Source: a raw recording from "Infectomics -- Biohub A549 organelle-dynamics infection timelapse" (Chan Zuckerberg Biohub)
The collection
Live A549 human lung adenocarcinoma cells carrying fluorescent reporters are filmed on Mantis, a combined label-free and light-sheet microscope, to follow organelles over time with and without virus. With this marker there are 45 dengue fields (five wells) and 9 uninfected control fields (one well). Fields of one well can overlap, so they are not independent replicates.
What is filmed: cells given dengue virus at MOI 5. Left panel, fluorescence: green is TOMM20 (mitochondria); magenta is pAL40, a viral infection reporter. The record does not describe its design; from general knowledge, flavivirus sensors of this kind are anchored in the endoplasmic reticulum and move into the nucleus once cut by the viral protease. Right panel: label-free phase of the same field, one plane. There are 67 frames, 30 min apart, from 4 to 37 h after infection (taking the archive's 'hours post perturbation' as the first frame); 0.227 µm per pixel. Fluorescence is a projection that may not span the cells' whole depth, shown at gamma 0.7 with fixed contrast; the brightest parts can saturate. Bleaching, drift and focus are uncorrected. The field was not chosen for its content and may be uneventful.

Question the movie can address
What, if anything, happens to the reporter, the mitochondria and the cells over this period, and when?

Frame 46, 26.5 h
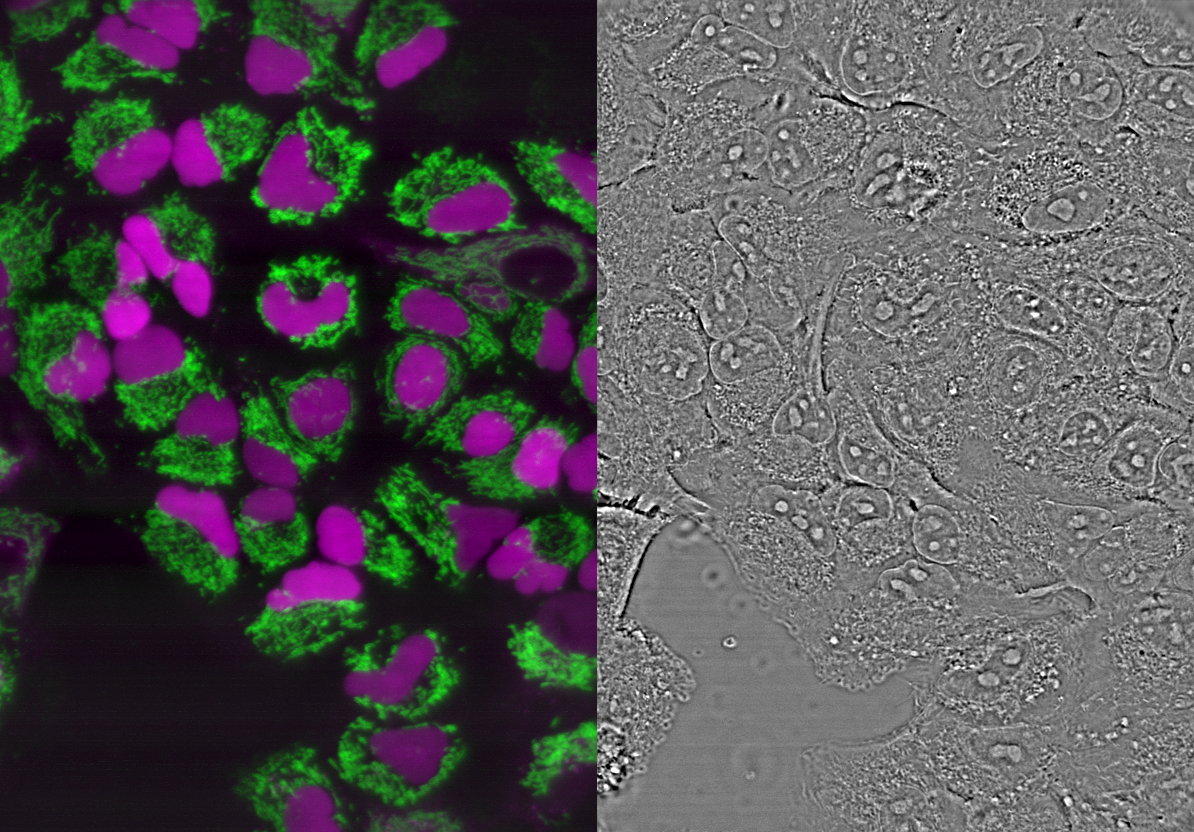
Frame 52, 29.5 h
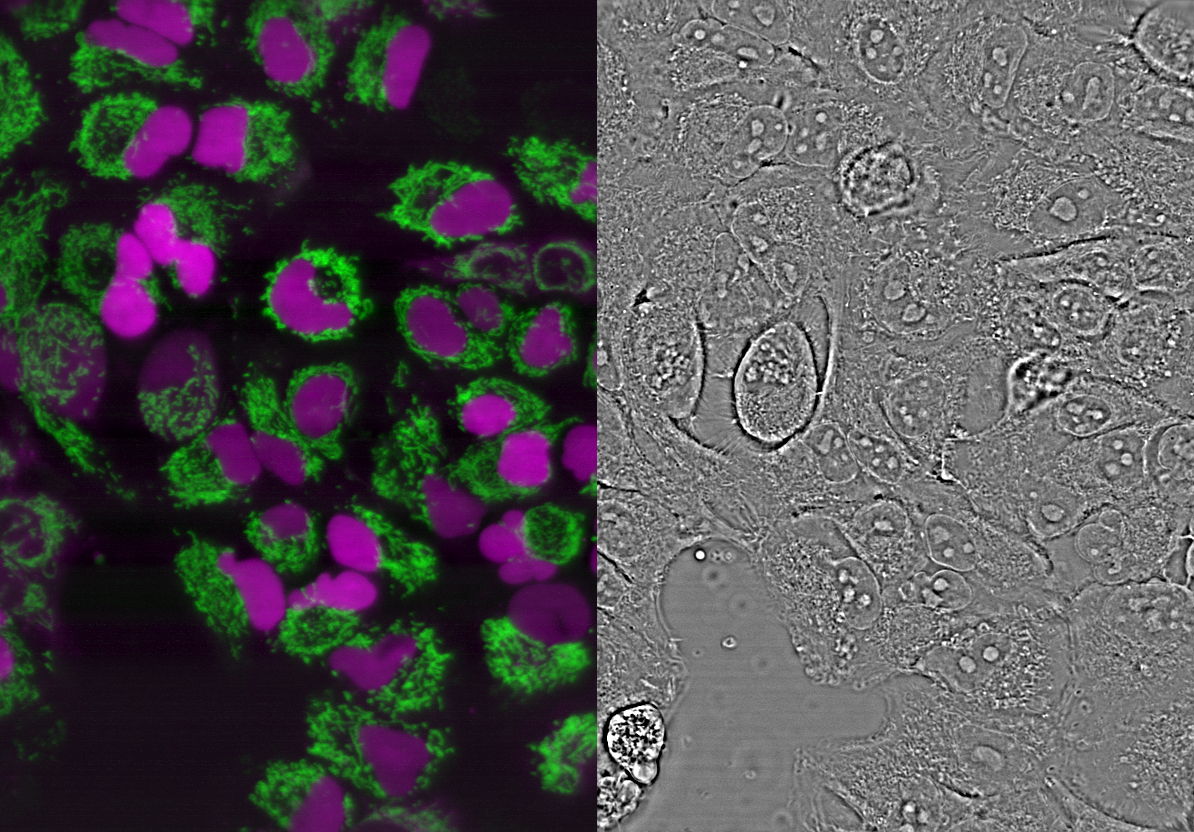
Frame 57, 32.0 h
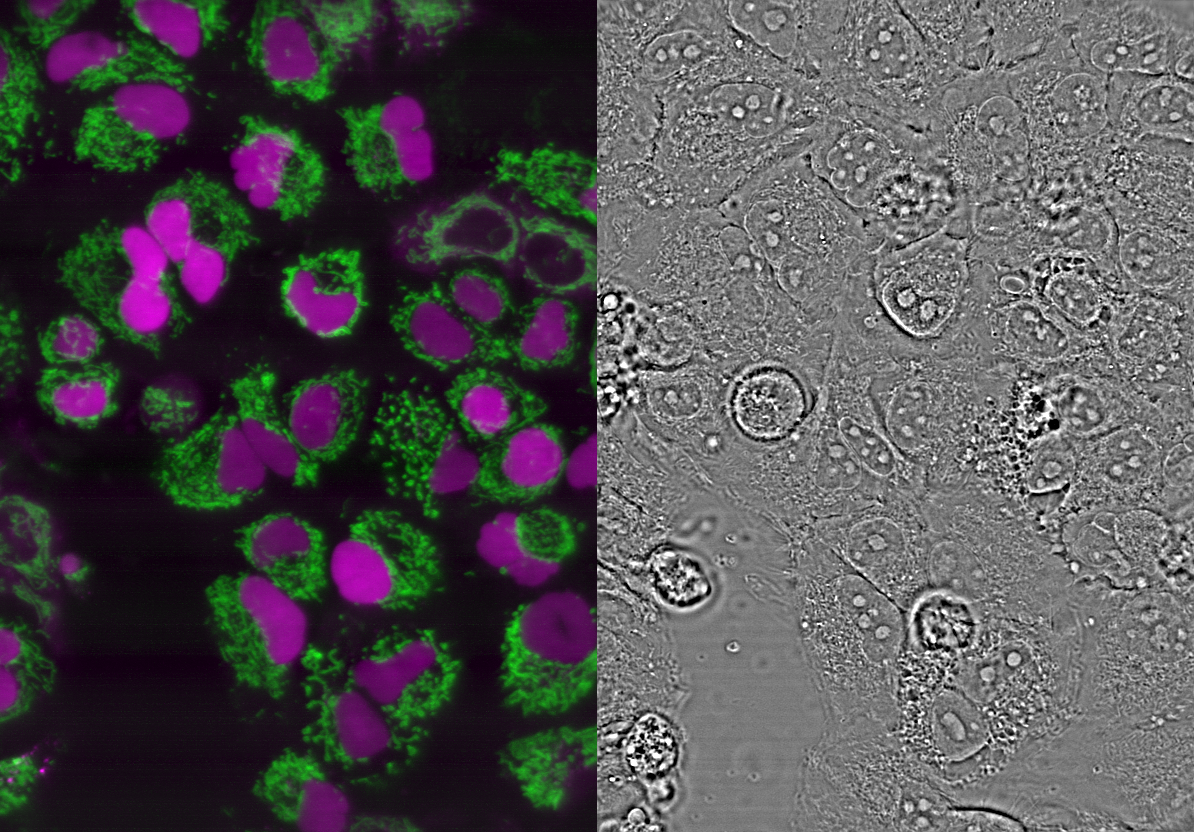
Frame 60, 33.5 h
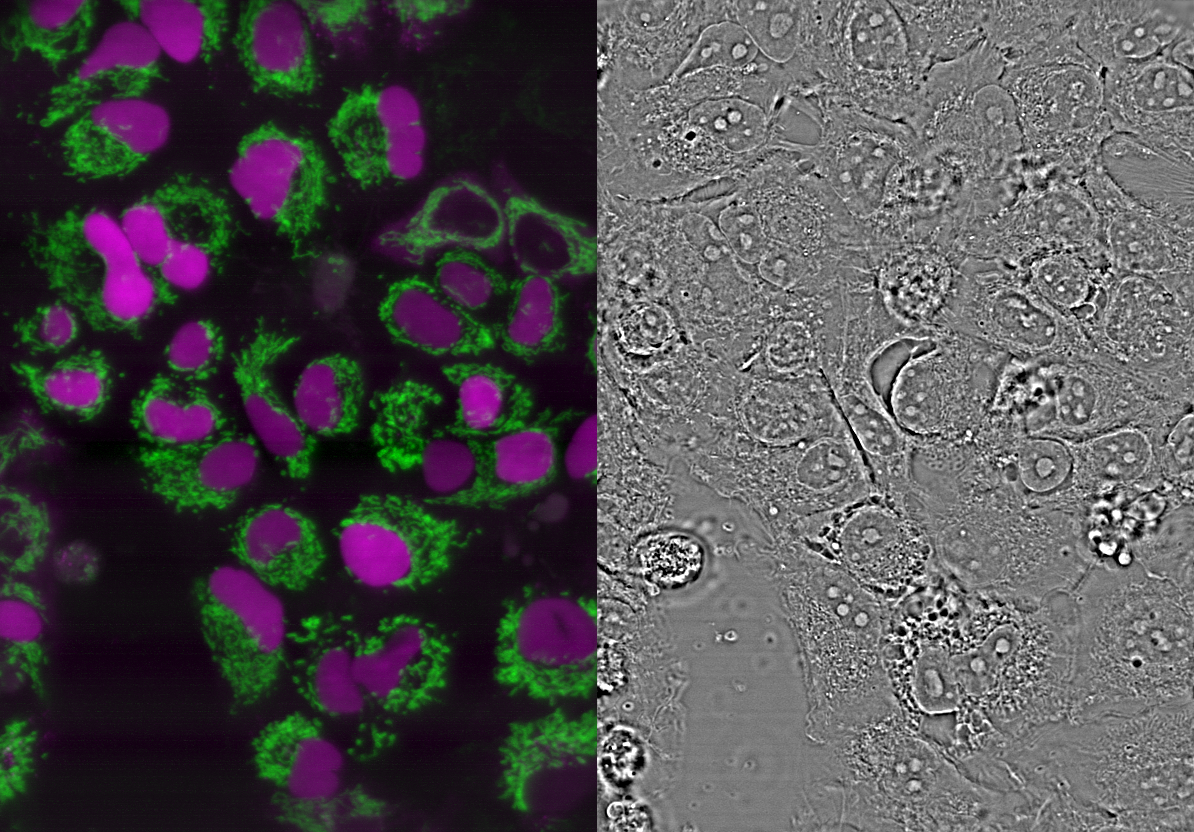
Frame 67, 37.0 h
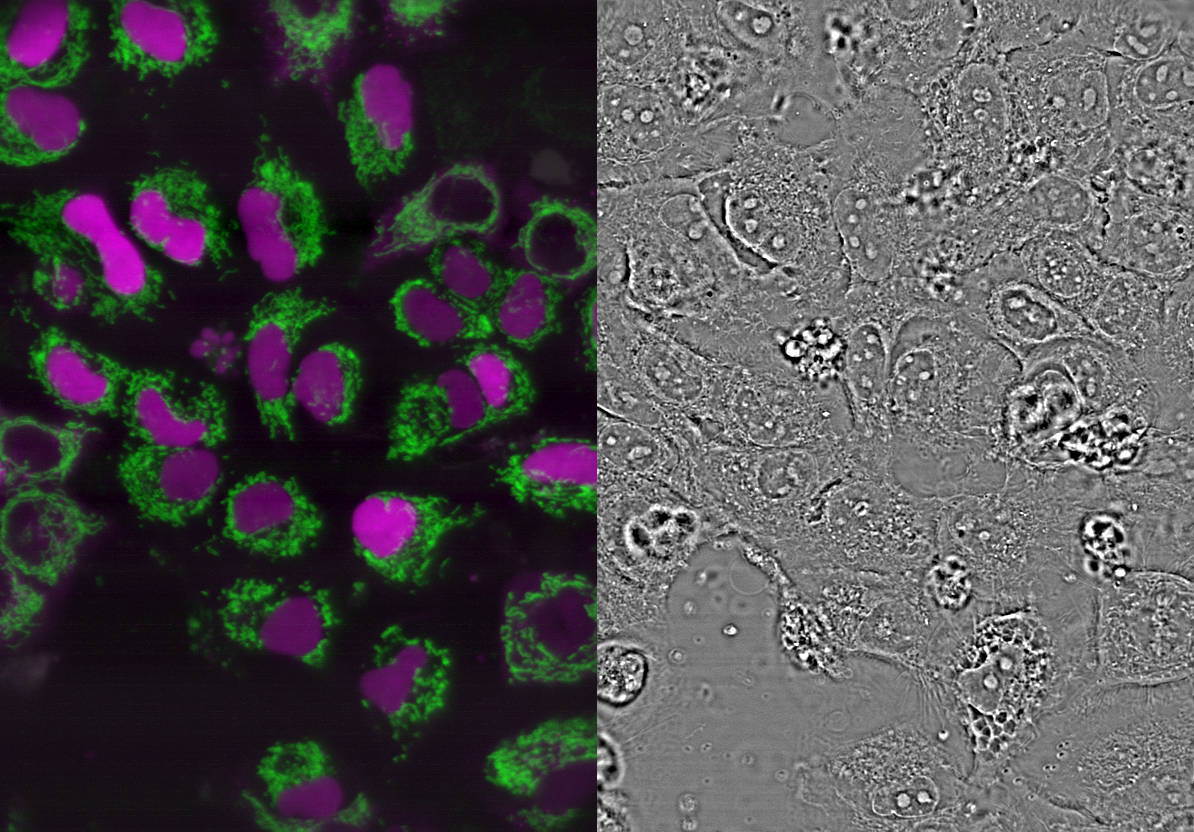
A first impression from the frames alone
A cell reaches toward an apoptotic neighbour, its mitochondria break into dots, then they regroup and it survives. Seen: a neighbour is a bleb cluster at 27.5 h. At 28.5 h the cell below has a thin TOMM20-containing strand pointing toward the fading remains. By 31 to 32 h its mitochondria are widely separated dots, with debris and vacuoles in the same place in phase. From 33.5 h they regroup, and by 37 h they ring a pocket beside an intact nucleus. Known: in macrophages, taking up apoptotic cells triggers mitochondrial fission that supports further uptake. Inference: this fragmentation may be a response to engulfment rather than mitofusin cleavage by dengue protease or early death. The notes do not consider engulfment as the cause.

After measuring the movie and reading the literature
Mitochondria scatter as an infected cell fills with vacuoles
In one dengue-infected lung cell the mitochondria scatter into short pieces and bunch up again while the cell fills with clear vacuoles that then recede; whether it swallowed its dead neighbour cannot be seen, and four of nine cells seen with such vacuoles had no visible corpse touching them at the start.

Untested first. Whether the corpse was swallowed, what the vacuoles are, whether mitochondria were cut or only pushed apart, and whether contact raises the chance of an episode could not be tested here.

What is seen. In the main movie a cell dies by blebbing at 27.5 h. The infected cell below extends one mitochondria-containing strand at 28.5 h; its mitochondria become short and scattered at about 30-32.5 h and regroup by about 34 h; its nucleus is intact at 37 h. Object size is 10-35 um2 before, 4.3 at 32 h and 10.9 at 34 h, then noisy; only the 32 h value is extreme within its frame, and the field median also falls.

What was missed. The gaps hold phase-dark vacuoles, 0-2 just before, 11 at 30 h and 20 at 32 h, which recede by eye as the mitochondria close up; the dark-area number stays high because the corpse drifts into the disc.

Is a corpse needed? Of nine vacuolated cells looked at in four dengue movies, four had no visible corpse touching at onset, three followed contact and two are unclear. One without visible contact, in B4, also shows scattered, smaller mitochondrial objects (24-41 um2 before, 5.4-14.7 during frames 56-60), but it sits at the field edge. So contact looks unnecessary, on a few cells chosen by ranking; it may still trigger some episodes.

Against this reading. Of four cells measured, size fell in step with vacuoles in two. In the B3 cell it fell earlier and never recovered; in the upper main cell it did not fall; the B4 cell did not recover either. Dengue-linked fragmentation may therefore contribute. Nor is the episode benign: the upper main cell looks to be dying an hour after clearing, and the A4 cell that recovered probably died later. Vacuoles persist at the end in one lower main cell. Uninfected cells show no honeycomb in the examples viewed, but controls are one well with few corpses.

Artefact. A projection can merge or separate mitochondria as a cell thins or rounds, so object size cannot prove fission. One phase plane cannot locate debris in depth. Frames 30 min apart leave order uncertain. Vacuoles seen independently in phase argue against projection making the whole event.

Literature. The nearest paper opened is on BK polyomavirus, with transient vacuoles and vacuolation around lysed cells. Zika vacuolation, dengue mitofusin cleavage in A549 and efferocytosis-linked fission are known. What is left is a small, unexplained set of receding vacuoles in dengue-exposed cells. Next tests: three-dimensional phase stack, ER or endolysosome marker, and a blinded contact count.

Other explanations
1. Engulfment triggers fission (first reader). For: contact comes before the change; late pocket and indented nucleus. Against: internalisation not shown; other4 shows scattering with no visible corpse; the right-hand neighbour touching the same corpse shows no step in object size (6.0-13.4), though it began low, so that is weak. As the cause here about 15%.
2. Corpse contact triggers the vacuoles. For: 3 of 9 vacuolated cells follow contact; the right-hand neighbour's dark area also rose, 0.06 to 0.17, though the corpse overlies its disc. Against: 4 of 9 without visible contact; a few uninfected cells beside corpses show no honeycomb. About 25% for this cell; this overlaps with the best explanation.
3. Dengue mitofusin cleavage. For: reporter is nuclear; known in A549 (PMC4696832); size does not recover in other4 or other5; field median falls. Against as sole cause: regrouping in the target. About 15% as main cause, likely as background.
4. A pre-death stage. For: the main upper cell loses its vacuoles at frames 51-52 and by 53 has swollen ring mitochondria and a shrunken body; a cell at the place of the recovered other3 cell is rounded and vacuolated at frame 60 and then a corpse. Against: target, other4 and other5 cells remain to the last frame viewed. About 15% for the target.
5. Imaging artefact alone: about 5%.

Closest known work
Nearest opened: PMC11581322 (passages): BK polyomavirus causes transient vacuoles that disappear without obvious harm, and late vacuolation starting in cells around lysed cells. Same: recession, and vacuoles beside dead cells. Differs: virus, cell, and vacuoles shown to be endo-lysosomal.
PMC4696832 (passages): dengue protease cleaves MFN1/2 in A549; short or fragmented mitochondria in cells expressing the protease. Same virus and cell line; the passages read do not tie it to vacuoles or describe recovery.
PMC7508361 (passages): Zika vacuolation of human myoblasts, called paraptosis-like; cites Monel 2017 (not opened). Same kind of flavivirus vacuolation; differs in virus, cell and link to death.
PMC10349065 (passages): efferocytosis induces mitochondrial fission in stromal cells, and is said to need it in macrophages. This is the reader's mechanism, in uninfected cells.
PMC8121593 (abstract only): dengue exposure vacuolates monocytic phagocytes. PMC9267113 (abstract only): drug-induced vacuoles in A549.
Left as possibly new: vacuoles that recede within hours in dengue-exposed A549 cells, seen with mitochondria.

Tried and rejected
Small-blob vacuole detector: rejected, fires on lipid droplets, controls score as high as dengue. Larger dark-blob detector: over TOMM20 signal above density 3 it gave 32, 19, 48, 47 in dengue and 1, 5 in controls, but above 4 only 4, 1, 7, 10 against 1, 0, and it also fires on corpses; a screen, not a rate. Whole-field tiles are a weak null. Alternative thresholds were run for the four comparison series of a check but not for the target; in other4 the high threshold already gave 7.4 at frame 50, before the vacuoles. Corpse detector mixes corpses and mitoses; controls had 14 and 32 detections against 84-188 in dengue, so controls offer little corpse contact. No formal contact test. Field A3 not opened. The other4 cell lies at the field edge, so off-field contact is possible.

